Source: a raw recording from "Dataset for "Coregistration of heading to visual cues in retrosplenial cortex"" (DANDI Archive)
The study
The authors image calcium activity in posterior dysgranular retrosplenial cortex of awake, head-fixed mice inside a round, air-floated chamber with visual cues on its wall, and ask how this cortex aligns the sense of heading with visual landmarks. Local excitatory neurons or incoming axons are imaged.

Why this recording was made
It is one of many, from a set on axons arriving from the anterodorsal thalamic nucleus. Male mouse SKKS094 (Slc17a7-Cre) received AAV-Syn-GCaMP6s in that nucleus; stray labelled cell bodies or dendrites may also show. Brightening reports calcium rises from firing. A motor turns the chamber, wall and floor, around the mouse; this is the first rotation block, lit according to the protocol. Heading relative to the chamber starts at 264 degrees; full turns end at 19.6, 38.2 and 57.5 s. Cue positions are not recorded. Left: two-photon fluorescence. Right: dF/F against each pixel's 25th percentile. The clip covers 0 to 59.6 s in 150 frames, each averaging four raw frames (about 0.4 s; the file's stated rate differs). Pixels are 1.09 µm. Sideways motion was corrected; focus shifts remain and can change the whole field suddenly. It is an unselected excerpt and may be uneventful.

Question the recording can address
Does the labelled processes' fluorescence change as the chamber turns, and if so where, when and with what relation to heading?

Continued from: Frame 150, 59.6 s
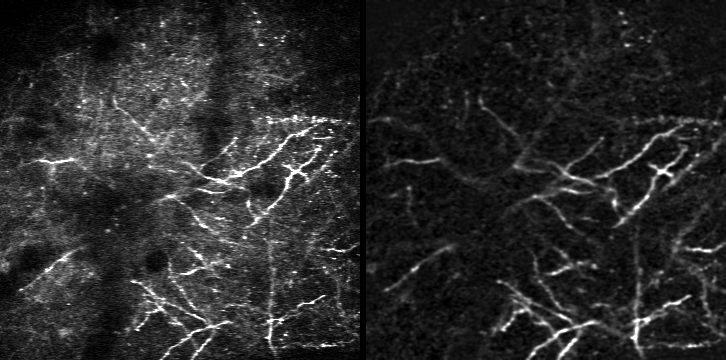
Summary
Thalamic axons carry a heading signal into retrosplenial cortex, and GCaMP6s in their boutons should report firing as the cues turn. Here stray dendrite-like arbors dominate, and they are best read as calcium events at nearly one depth. Different arbors light up in 0.4 to 0.8 s at 4.0, 8.0, 31.6, 35.2, 50.4 and 59.6 s, and those followed long enough mostly fade in place with time constants of about 1.4 to 2.7 s.

Several fire repeatedly in the same shape. A forked process does so near 3, 9.6, 15.2 and 18.4 s, a pair beside the vessel at 10.8, 14.0, 18.8 and 30.0 s, and a lower-edge branch near 9.6, 11.6, 21.2, 25.6, 46 and 54.4 s. Fixed puncta, gaps and vessel shadows stay put through these events. The one clear depth excursion is brief, at 51.2 to 51.6 s. Slow drift cannot be excluded. Beaded strings, probably thalamic axons, brighten by 49.2 s.

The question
Partly. Fluorescence does change, strongly, in dendrites on both sides of the large vessel and more weakly in puncta. The neuropil is brightest in the first ten seconds. No relation to heading repeats over three turns. The lower-edge branch fires at headings near 74, 111, 297, 23, 46 and 208 degrees. Bursts at 31.6 and 50.8 s share a heading near 136 degrees, but they involve almost entirely different dendrites, and the first turn had no comparable one. The row of puncta brightens about 40 degrees into a turn at 40.4 and 59.6 s, but not at 21.7 s, and it also brightens at other headings. About 400 puncta repeat no better at matched headings than at mismatched ones. Strong tuning in a third of them would have shown, but weaker or rarer tuning would not, so thalamic heading tuning is neither shown nor excluded.

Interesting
1. Stray dendrites fire in separate, repeated bursts. In visual cortex, tuft events are usually shared across a neuron's whole tuft (PMC6974354), so each arbor may be one cell. Confidence that these are calcium events is high, and that each arbor is one cell is low. How the cells were labelled is open, since tracing finds few retrosplenial neurons projecting to the anterodorsal nucleus (PMC10932540). Volume imaging and histology would test both.

2. The recorded heading nearly stalls between 3.0 and 4.5 s, and a large dendritic event comes at 4.0 s. A jolt or changed visual motion might arouse the mouse. Confidence in any link is low. Deliberate pauses, with pupil and movement recording, would test it.

3. Beaded strings brighten together by 49.2 s. They may be boutons of one axon or of several firing together. Confidence is moderate that they are axons and low that they share one. The thicker row beside them flanks a dim shaft and may instead be a spiny dendrite. Sparser labelling and many more turns would show whether either follows heading.

